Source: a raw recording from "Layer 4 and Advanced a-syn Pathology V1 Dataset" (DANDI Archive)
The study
Alpha-synuclein preformed fibrils, which seed Lewy-like aggregates, were injected into mouse primary visual cortex (V1). Neuronal calcium was imaged there in living mice, in layer 4 at 3-6 months after injection and, in another mouse line, at a later stage.

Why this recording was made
It is one of many runs, not chosen for what it shows. It is a spontaneous activity run in Scnn1a-Cre:GCaMP8s mouse 1270, 3 months after injection; the file does not say whether this mouse got fibrils or was a control. GCaMP8s, mainly in layer 4 excitatory neurons, brightens when they fire and does not label aggregates. Left: two-photon fluorescence. Right: the same field as dF/F against each pixel's 30th percentile in the clip, black 0% to white +153%; fine speckle is noise and embossed edges are tissue motion. The clip covers 59.6 s (raw frames 478-1077 of 3000, taken at 10 Hz), with 4 averaged per frame, about 0.4 s each, so faster events are blurred. Frames were rigidly aligned (largest shift 7 px), smoothed and reduced from 512 to 320 px. No bleaching correction is stated. Spatial scale is not recorded; the picture may be rotated or mirrored.

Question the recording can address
Which cells, if any, change in calcium signal during this minute, when, and how are any changes distributed across the field and in time?

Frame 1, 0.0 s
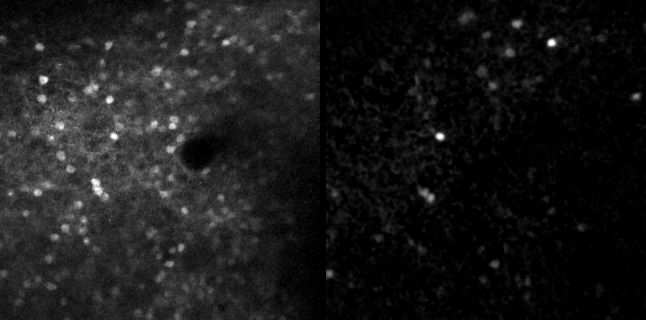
These are layer 4 excitatory neurons of mouse V1, which receive visual input from the thalamus, excite one another and send activity on, mainly to layer 2/3. Unlabelled inhibitory interneurons normally hold their firing sparse. When a neuron spikes, calcium enters through voltage-gated channels and binds GCaMP8s, so its soma brightens, then dims as calcium is cleared. Alpha-synuclein is concentrated at presynaptic terminals, and seeded aggregates could alter transmission and firing. This run samples spontaneous activity at 3 months, but the mouse's treatment is unknown and no aggregate is labelled, so it cannot by itself show an effect of pathology.

At the start, the network is sparsely active. Dozens of somata are visible amid diffuse, probably neuropil, fluorescence, but only two, well apart, have strongly raised calcium over their own baselines. A touching group and a few scattered cells are moderately raised, one of them far beyond the dark round gap, which is probably a blood vessel cut across. Many somata with bright raw fluorescence show almost no dF/F, so their brightness probably reflects indicator level or steady calcium. One frame cannot tell whether the raised cells are starting or ending a transient.

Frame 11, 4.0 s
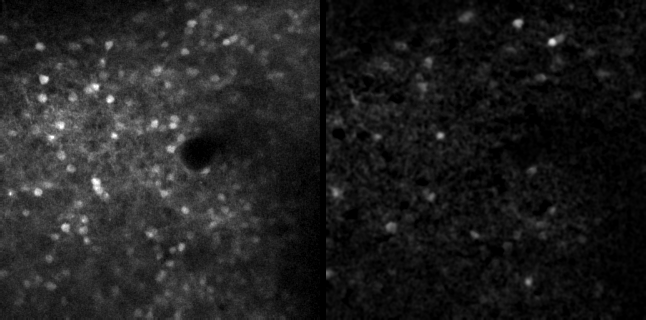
The strongly active cell to one side of the vessel is coming out of a transient: its calcium stays high through 1.6 s, falls steeply to about half by 2.4 s, then lingers at that level or somewhat below through 4.0 s. GCaMP8s usually decays faster than this after one spike, so the cell probably fired a train that tapered off and kept firing at a lower rate.

The other strongly active cell dims, then brightens again by 2.8 s, suggesting a second burst. One nearby neuron and the touching group also recover around then, while a previously quiet cell starts at about 1.6 s, peaks around 2.8–3.2 s and fades. This loose overlap could reflect shared input or recurrent excitation, but a single coincidence may be chance. Most somata do not join, so activity remains sparse and changes membership.

By 4.0 s a few other cells are modestly raised, and weak dF/F is more widespread. That may be neuropil activity, though dark spots and edges suggest tissue movement contributes.

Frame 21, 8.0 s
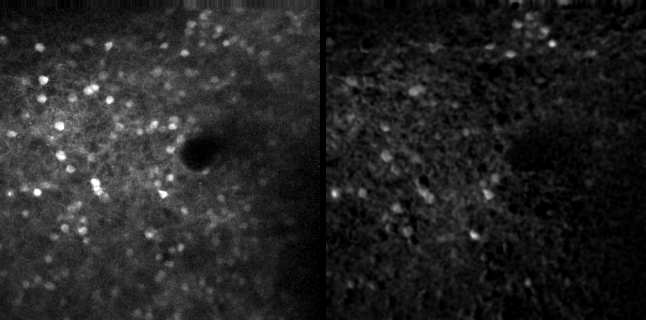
Activity builds in two separate local groups, then the diffuse signal rises across most of the field as the brain is displaced. In the cluster near the field margin, two cells already raised at 4.0 s become strongly active by 4.8–5.2 s and a neighbour joins; all three are weaker by 8.0 s. Across the field, a soma with little signal at 4.0 s climbs to a peak at 6.0–6.4 s and has lost more than half of it by 8.0 s. That multi-frame rise suggests accumulating spikes, since GCaMP8s would rise much faster than this after a single one.

Meanwhile, a nearby cell holds a moderate plateau from 4.8 to about 6.8 s. As these cells dim, a touching pair and a few others rise modestly. The overlap fits shared input or recurrent excitation, but independent bursts remain possible.

From 6.8 s the whole tissue sits displaced, probably because the mouse moves, and diffuse dF/F climbs with it, to about 11% in the typical pixel by 8.0 s. Arousal with movement could drive neuropil activity, but a changed focal plane could also contribute, and could explain some late gains, including a cell near the vessel. Most somata stay near baseline.

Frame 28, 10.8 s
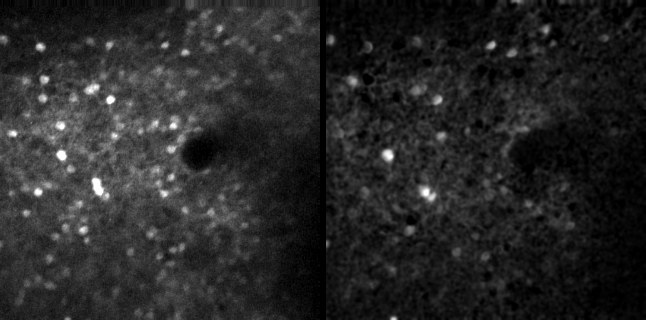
A few layer 4 neurons keep firing while others fall quiet, and the diffuse signal stays high while the brain remains displaced. A soma modestly raised at 8.0 s climbs by 8.8 s, is strongly active by 9.6 s and stays high to 10.8 s. A touching group not far away follows, rising mainly between 8.8 and 9.6 s and also holding. With GCaMP8s, a plateau longer than a second suggests continued spiking rather than slow clearance after one burst. Another soma gains more moderately by 9.6 s and persists.

The pair beside the vessel does the opposite, staying raised through 8.8 s and fading by 9.6 s. Crescent-shaped edges on several somata show tissue displacement, so this pair's loss could be partly focal. Nearby cells do not all change together, however, so motion alone poorly explains the sustained gains.

Diffuse dF/F peaks near 8.4 s, eases, and rises again at 10.8 s. Neuropil probably contributes, since the rise is uneven across the field, but an axial shift cannot be excluded during the movement. The overlapping somatic plateaus could reflect shared thalamic or recurrent drive, though staggered onsets also fit independent firing. Most somata remain near baseline.

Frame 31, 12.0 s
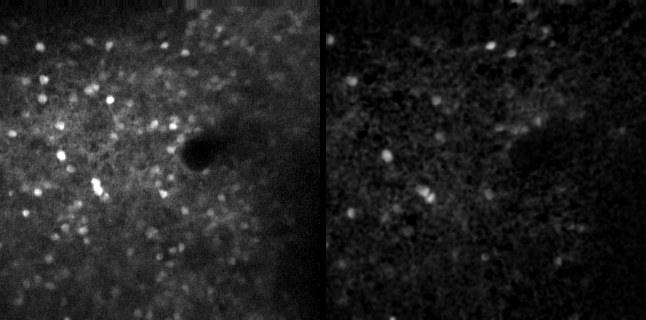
The layer 4 neurons that had sustained their firing now wind down as another cell fires a brief burst. The strongest soma holds high calcium through 11.2 s, then dims stepwise to a moderate level by 12.0 s, so its spiking probably slows or stops while calcium is cleared. In the touching group, the larger cell loses about a quarter of its signal by 11.2 s while its smaller partner stays high and fades later. Their separate time courses suggest that they do not simply fire as a unit, though small shifts could change how their signals overlap.

A soma near the field margin, quiet at 10.8 s, is strongly active by 11.2 s, peaks near 11.6 s and is already falling at 12.0 s. This abrupt rise fits a short burst better than gradual spike accumulation.

Diffuse dF/F is at its highest across the field at 11.2 s, most clearly beside the vessel, then weakens. It peaks while the brain is still displaced, so neuropil activity accompanying movement is plausible, but a focal change could contribute. A few other somata remain raised, so somatic firing stays sparse and staggered rather than network-wide.

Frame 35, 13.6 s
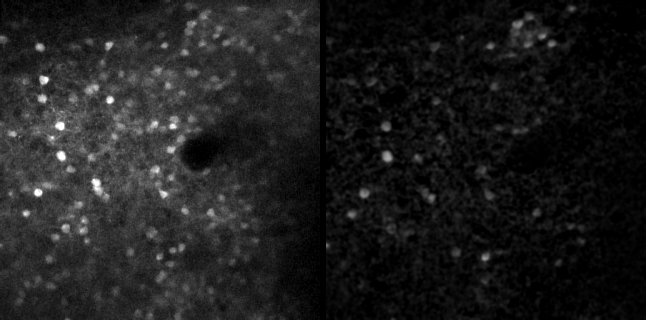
Activity passes from one strongly firing layer 4 neuron to a local group. A soma still raised at 12.0 s brightens again by 12.8 s, stays high at 13.2 s and falls clearly by 13.6 s, consistent with renewed spiking followed by calcium clearance. The touching pair keeps fading, so its drive does not return with this neuron's.

Near the field margin, several clustered neurons and the diffuse signal between them begin to rise at 13.2 s and are clearly raised by 13.6 s. Shared input or local excitation could recruit such a group, with neuropil contributing, but a focal shift bringing these somata into plane could also do so. Elsewhere, a neighbour of the strong soma and another separate cell also rise by 13.6 s, so new activity is not confined to the cluster.

Diffuse dF/F beside the vessel rises again at 12.4 s along with crescent edges on somata and the vessel rim, which favours movement over neuropil firing there.

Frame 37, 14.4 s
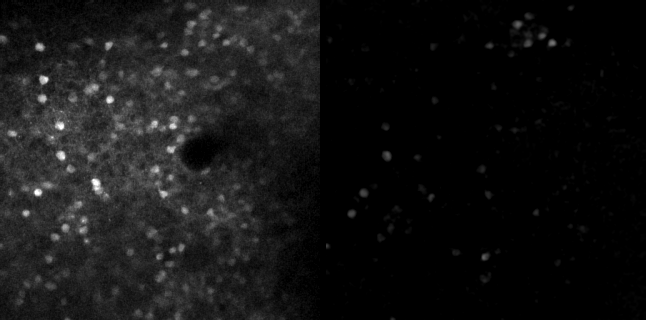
The clustered layer 4 neurons near the field margin stay active while the diffuse signal around them and across the field falls. Several cluster somata hold raised calcium through 14.0 s, and some remain among the strongest in dF/F at 14.4 s. Their persistence makes a momentary focal shift less likely as the whole explanation and fits continued or repeated spiking, perhaps from shared drive.

Near the vessel, a weakly raised soma brightens at 14.0 s and is already falling at 14.4 s, as expected from a short burst. The earlier strong neuron keeps declining, to under a third of its 13.2 s signal by 14.4 s, and its newly raised neighbour fades too.

By 14.4 s raw diffuse fluorescence has dropped by about 15% over most of the field. Somata keep nearly the same contrast above their surroundings, fine detail stays sharp and the vessel dims less, which argues against loss of illumination or focus. Neuropil activity is the likelier source, subsiding as the brain settles back into place; in other V1 recordings, neuropil fluctuates far more coherently across the field than somata do (PMC5519560). Resting somata dim mainly with this haze, so network-wide silencing of their spiking should not be inferred.

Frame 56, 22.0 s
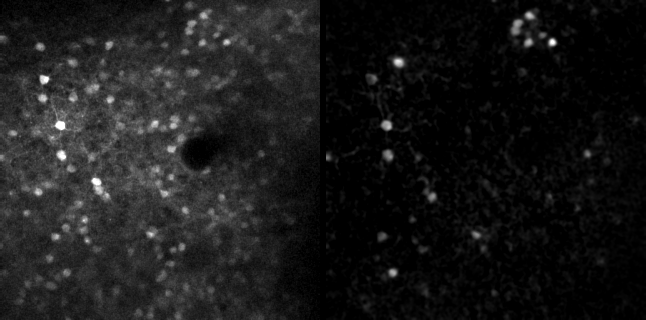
Local activity in the cluster near the field margin builds into its strongest sustained episode so far, then weakens. Several somata brighten between 15.6 and 16.8 s, are strongest around 19.6 s and mostly dim by 22.0 s, while one stays high. Signal lasting this long fits repeated spiking, and the joint rise probably reflects shared thalamic or recurrent drive. Faint diffuse dF/F around them at 19.6–20.8 s could be local neuropil.

Other neurons keep separate schedules. One soma stays raised throughout, whereas the smaller touching cell brightens by 16.8 s, is joined more visibly by its partner near 20.8 s, then fades.

At 22.0 s, a soma near the persistent one becomes strongly raised together with thin processes around it, consistent with spikes backpropagating and admitting calcium into dendrites. Other somata appear at once, but many resting cells also dim in raw fluorescence, so a focal shift probably contributes. These simultaneous gains are therefore weak evidence for coordinated recruitment.

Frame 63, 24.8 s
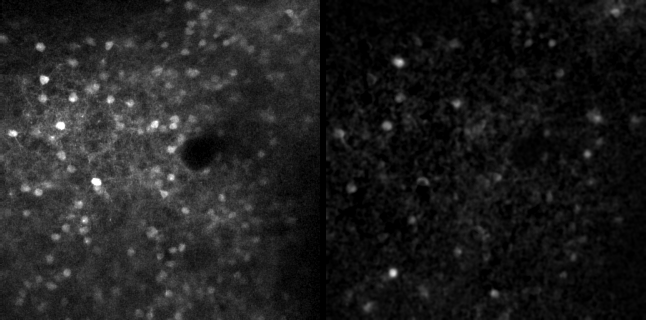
Activity is turning over: the cluster near the field margin ends its long episode as other layer 4 neurons start to fire. Its somata decline steadily from 22.0 s, most to about half by 23.2 s, and are faint by 24.8 s, which suggests their shared drive wanes gradually rather than switching off.

The soma that showed thin processes at 22.0 s brightens further, stays high from 22.4 to 23.6 s, then declines. Its processes fade while the soma is still bright. Thin dendrites generally clear calcium faster than somata, but slipping out of focus would look similar. Two somata elsewhere stay raised throughout, so not all activity is handed over.

A previously quiet neuron near the declining soma rises by 24.0 s and dims by 24.8 s, as another nearby and several scattered cells brighten, including one beyond the vessel. Diffuse dF/F also spreads from 24.0 s, sparing the vessel. Neuropil input could be increasing, but a crescent on one soma at 24.8 s shows that tissue movement contributes.

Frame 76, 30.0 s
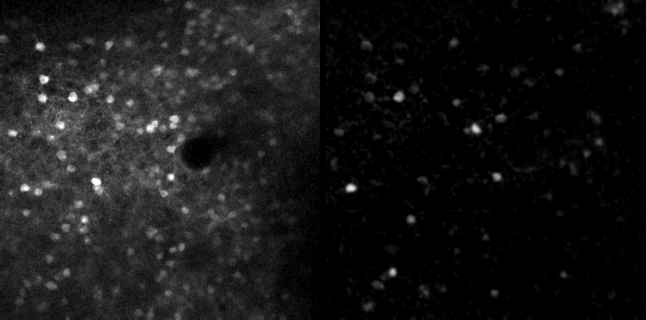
Several well-separated layer 4 neurons now build into overlapping, sustained activity while others wind down. The strong soma of 24.8 s fades in steps to a faint residual by 28.4 s, as a weakly active neighbour strengthens from 26.4 s. That neighbour, one of a touching pair near the vessel and a soma near the field margin are all strongly raised at 28.4–29.2 s. Another cell by the vessel gains moderately by 27.2 s and persists. These climbs over about two seconds suggest accumulating spikes rather than single events, and their loose synchrony across the field could reflect shared thalamic or recurrent drive. A separate strong soma stays high almost throughout, so its timing is different.

Crescents on several somata and the vessel rim from 27.2 s show displacement, which may explain some weaker gains; the strongest cells brighten as whole somata, favouring real calcium rises. By 30.0 s the pair and the neighbour dim, but background dF/F drops too, so a focal or brightness change may contribute. The earlier diffuse rise has not led to network-wide firing.

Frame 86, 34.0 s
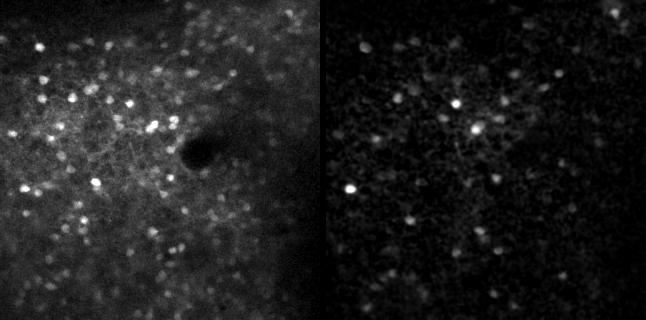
Firing shifts between neighbouring layer 4 neurons while a few others keep their calcium high. The neuron that had begun to dim by 30.0 s recovers and stays strong through 32.8 s, then drops clearly by 34.0 s, so its firing probably resumed before tapering off. A nearby weakly raised soma climbs from 32.0 s, is strong by 32.8 s and is among the strongest at 34.0 s, consistent with accumulating spikes. The handover could involve recurrent excitation, but their activity overlaps for over a second and chance timing is possible.

In the touching pair near the vessel, one cell stays high and its partner joins from 32.8 s. The persistent strong soma near the field margin continues, whereas the other margin soma fades by 31.2 s. Farther off, a small group appears by 32.8 s and persists.

At 34.0 s, diffuse dF/F rises around the pair and its active neighbour, sparing the vessel, with a faint thin process nearby. Local dendritic or axonal calcium may be rising, but a focal shift could also reveal such processes.

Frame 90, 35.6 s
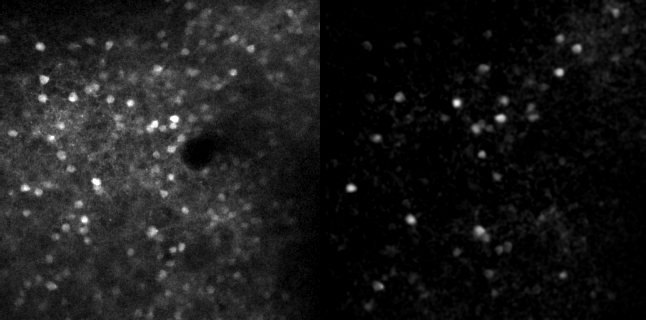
Activity spreads to a local set of layer 4 neurons near the vessel, then subsides as new cells brighten farther away. At 34.4 s, two somata close to the touching pair strengthen together with a separate cell farther off, while two others near the vessel become modestly raised. One of the close somata peaks near 34.8 s, and most of the set is weaker by 35.6 s. In the pair, the stronger cell slips slightly at 34.4 s while the signal at its partner peaks then, and both fall by 35.2 s. Mixed changes among close neighbours make one shared focal shift a poor explanation; common thalamic or recurrent drive probably contributes.

Diffuse dF/F around this set is strongest at 34.4–34.8 s and largely gone by 35.6 s, while several somata are still raised. This fits brief neuropil activity, although an edge on the vessel rim at 34.8 s shows movement. The pair's strong neighbour stays high through 35.2 s, whereas the persistent margin soma finally weakens by 35.6 s.

In another corner, one soma rises by 35.2 s and another abruptly by 35.6 s. Diffuse signal rises there as background falls elsewhere, so uneven focal displacement may contribute.

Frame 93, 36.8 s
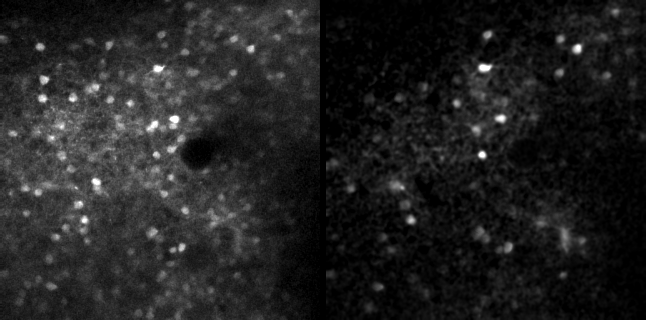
Two layer 4 neurons step up their firing while others fade, and a diffuse signal rises around them. A moderately raised soma brightens from 36.0 s, is strong by 36.4 s and stronger still at 36.8 s with a short process at its side, consistent with accumulating spikes and perhaps calcium entering a proximal dendrite. A smaller soma nearer the vessel climbs over the same frames, and a cell closer to the field margin also gains. Another strong soma in this region fades stepwise, as does the separate bright margin cell, so activity again changes membership.

Diffuse dF/F spreads from 36.4 s, sparing the vessel. Raw diffuse fluorescence is nearly a tenth higher at 36.8 s than at 35.6 s, while the typical soma gains much less, so neuropil activity could contribute. Elongated, branching structures also appear beyond the vessel and become clearer through 36.8 s. The somata around them keep their places and outlines, so a large focal shift is unlikely; active processes or a small axial shift could each bring them out, and the movie does not separate these. This makes the joint gains weak evidence for coordinated recruitment.

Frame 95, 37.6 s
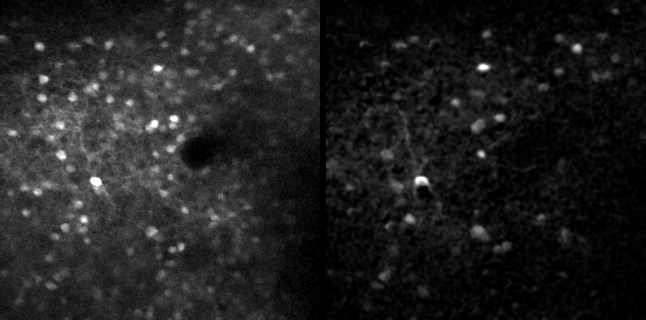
A layer 4 neuron that had barely stood out in dF/F probably fires a burst that carries calcium into its processes. Its soma shows only a faint edge at 37.2 s, but by 37.6 s it is the brightest in raw fluorescence, about a fifth brighter than in the frame before, and a long, thin, curving process appears with it. Spikes backpropagating into a dendrite would explain both, although an axon is possible. The soma belongs to a touching group, and its flat edge in dF/F lies where it meets a neighbour that is below its own baseline, seen as the dark patch. A shift of under a pixel explains the faint edge at 37.2 s but not this rise.

The earlier active neurons hold through 37.2 s, then the small soma near the vessel weakens clearly and the strongest one slightly, so their firing may be tapering. A neighbour of the former touching pair's region gains moderately, but its crescent at 37.2 s makes this uncertain.

The branching structures beyond the vessel and the diffuse dF/F around them fade, so their brightening was transient rather than a spreading wave.

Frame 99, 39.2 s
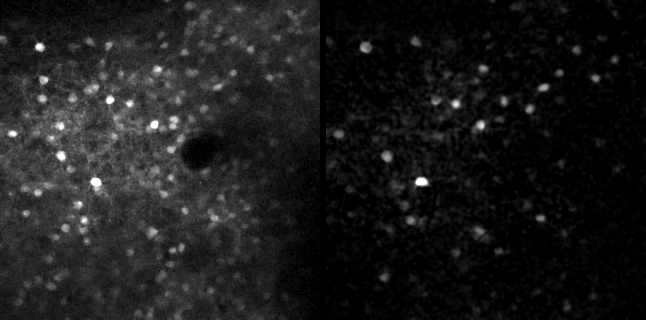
The neuron that had just brightened keeps its calcium high through 39.2 s, while its processes show only a briefer rise. At 38.0 s several thin processes radiate from opposite sides of its soma, which favours dendrites over a single axon; they weaken by 38.8 s and are almost gone at 39.2 s. Dendrites usually clear calcium faster than the soma, so the burst may be tapering, though loss of focus would look similar. Its bright flat edge persists after the dark patch on its touching neighbour shrinks, so displacement does not explain its signal.

Two neighbours join it at 38.0 s, each with its own thin processes: one nearby that peaks near 38.4 s, and one at the field margin that is raised through 38.8 s. Three cells lighting up soma and processes within about 0.4 s suggests shared drive, though their processes cross, diffuse dF/F rises around them and a focal contribution remains possible.

Elsewhere, the previously strongest soma fades and the small cell near the vessel falls almost to baseline, as another strengthens by 38.4 s and one of a touching pair by 38.8 s. A distant margin cell's burst fades by 39.2 s. Membership keeps changing without network-wide firing.

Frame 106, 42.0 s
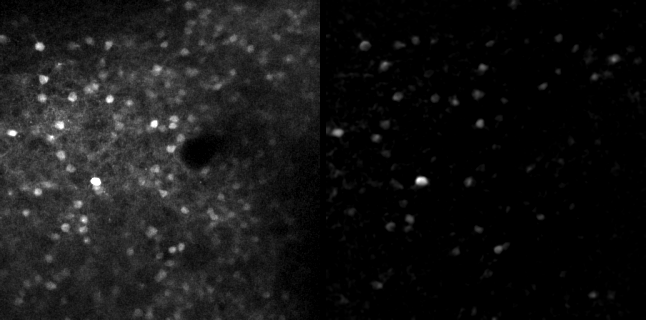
The margin soma and its neighbour fire together a second time, while the neuron that brightened at 37.6 s keeps its calcium high. The margin soma, raised at 38.0–38.8 s and lower at 39.6 s, is strongly raised by 40.0 s and peaks at 40.4 s, with a thin process running toward the neighbour. The process is gone by 40.8 s but the soma stays raised, consistent with a burst carrying calcium briefly into a dendrite. The neighbour peaks at the same time, as it did in the first episode, then fades almost away by 42.0 s. Repeated co-activation favours shared drive, but the process does not show that the two cells are connected.

By 40.8 s a previously quiet, small soma brightens with processes radiating from it, which also fade before the soma does. Diffuse dF/F rises at 40.0–40.8 s and falls by 42.0 s, so neuropil activity or a focal shift could contribute.

The long-active neuron has now been bright for over four seconds, favouring repeated spiking; its flat edge still follows the border with its touching neighbour. Several cells near the vessel dim, while one farther off gains by 42.0 s.

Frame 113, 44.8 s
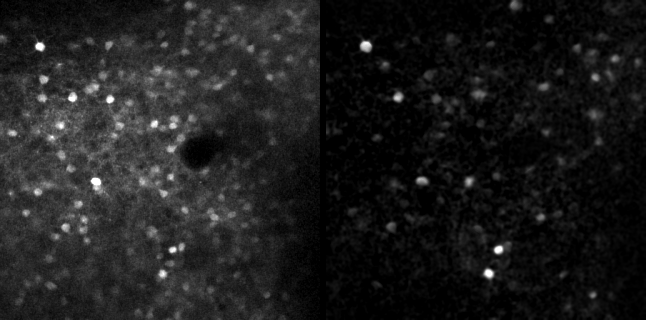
Firing moves to new layer 4 neurons as the long-active one winds down. That neuron's dF/F weakens stepwise from 42.0 s to a moderate level by 44.8 s, suggesting that its sustained spiking is easing, and the margin soma raised at 40.0 s is faint by 44.0 s.

A soma nearer the vessel brightens at 42.8 s with a thin process that is gone by 43.2 s, while the soma stays raised, the pattern expected from a burst briefly carrying calcium into a dendrite. A corner soma is strong by 44.0 s, with fine processes radiating from it, and holds.

Farther off, two close but separate neurons, modestly raised from about 42.4 s, step up together at 44.4 s and remain high. Shared drive or local excitation could synchronise them. Focal shift is a poor explanation because one cell's touching partner stays weak.

Mottled diffuse dF/F increases from 43.2 s. Neuropil activity may contribute, but a small brightness or focal change could produce it too.

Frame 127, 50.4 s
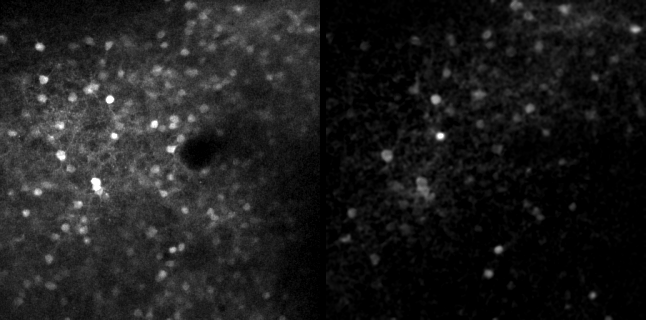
A set of layer 4 neurons that fired together for several seconds winds down, and by 50.4 s a different local group starts. The corner soma and the two farther-off neurons stay strong through 47.6 s, weaken from 48.4 s and are clearly dimmer by 49.6 s. Their sustained calcium fits repeated spiking, and their overlapping decline across the field could reflect waning shared drive. The soma between the corner cell and the vessel is strongest near 46.8 s, when a thin process shows beside it, and is nearly gone by 50.4 s. A nearby cell, weak at 44.8 s, instead climbs to a peak around 47.6–48.4 s and remains moderately raised, so a single focal shift does not explain everything.

At 50.4 s, a small soma brightens abruptly, probably firing a burst, as another soma rises and the long-active neuron's touching neighbour gains with diffuse signal around it. Local drive is possible. The diffuse dF/F is patchy, raised on one side of the field and reduced on the other, while the tissue hardly shifts sideways; regional neuropil activity or a tilt of the focal plane could each produce that.

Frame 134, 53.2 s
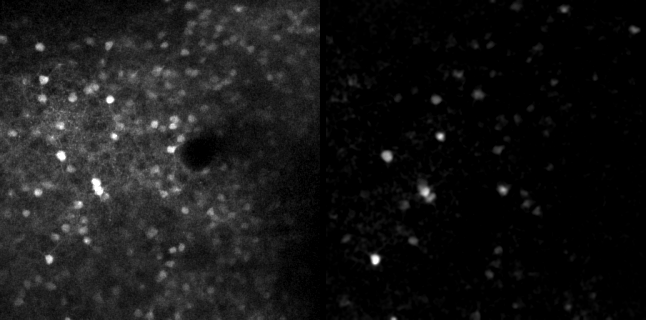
A fresh set of layer 4 neurons fires in staggered order while the earlier farther-off pair finishes. The soma at the vessel rim rises from 50.8 s, peaks at 51.2 s and is much weaker by 52.0 s, consistent with a short burst. At 51.2 s a soma in the field's corner region steps up with thin processes, which largely fade by 52.4 s while the soma climbs further and is the strongest at 53.2 s. That again fits dendritic calcium clearing first as spiking continues. Another cell near the vessel first shows a thin process, then is strong by 52.0 s and holds.

The long-active neuron's touching neighbour strengthens through 52.8 s, and a separate margin soma also gains. The small soma that fired at 50.4 s stays high, so its event was sustained rather than a single brief burst.

Diffuse dF/F peaks near 51.2 s with these onsets, suggesting shared input, then nearly vanishes by 53.2 s. Because weakly raised somata dim with it, a focal or brightness change may contribute.

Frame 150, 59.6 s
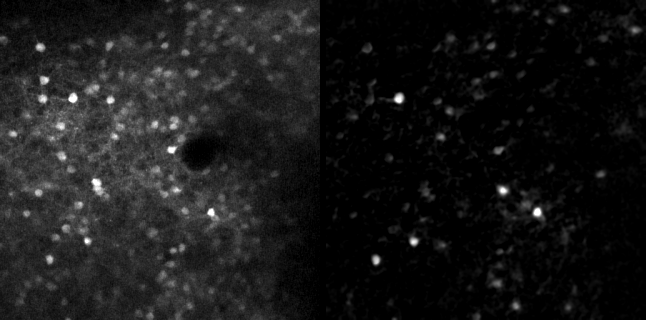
Firing moves once more to new layer 4 neurons as the earlier set winds down. The margin soma strong at 53.2 s is nearly gone by 56.4 s, and the long-active touching group fades from 56.4 s to a faint residual. Beyond the vessel, a barely raised soma steps up at 56.4 s, is near its maximum by 56.8 s and holds, while its moderately active neighbour becomes strong at 58.4 s. Local excitation or shared input could link them, but a two-second lag also fits independent firing.

A distant soma climbs from 54.4 s to its strongest at 59.6 s, with a short process beside it, as expected from accumulating spikes, and another small soma rises over the last two seconds. The corner soma stays high for several seconds, then declines by about a third, so its firing was sustained.

Diffuse dF/F rises at 55.2 s, vanishes by 57.6 s and partly returns, probably mixing brightness or focal changes with neuropil activity. The main gains and losses do not follow it, favouring real calcium changes. Across the minute, somatic firing stays sparse and shifting; only the diffuse signal changes across the whole field, most strongly early on. None of this can be linked to pathology.

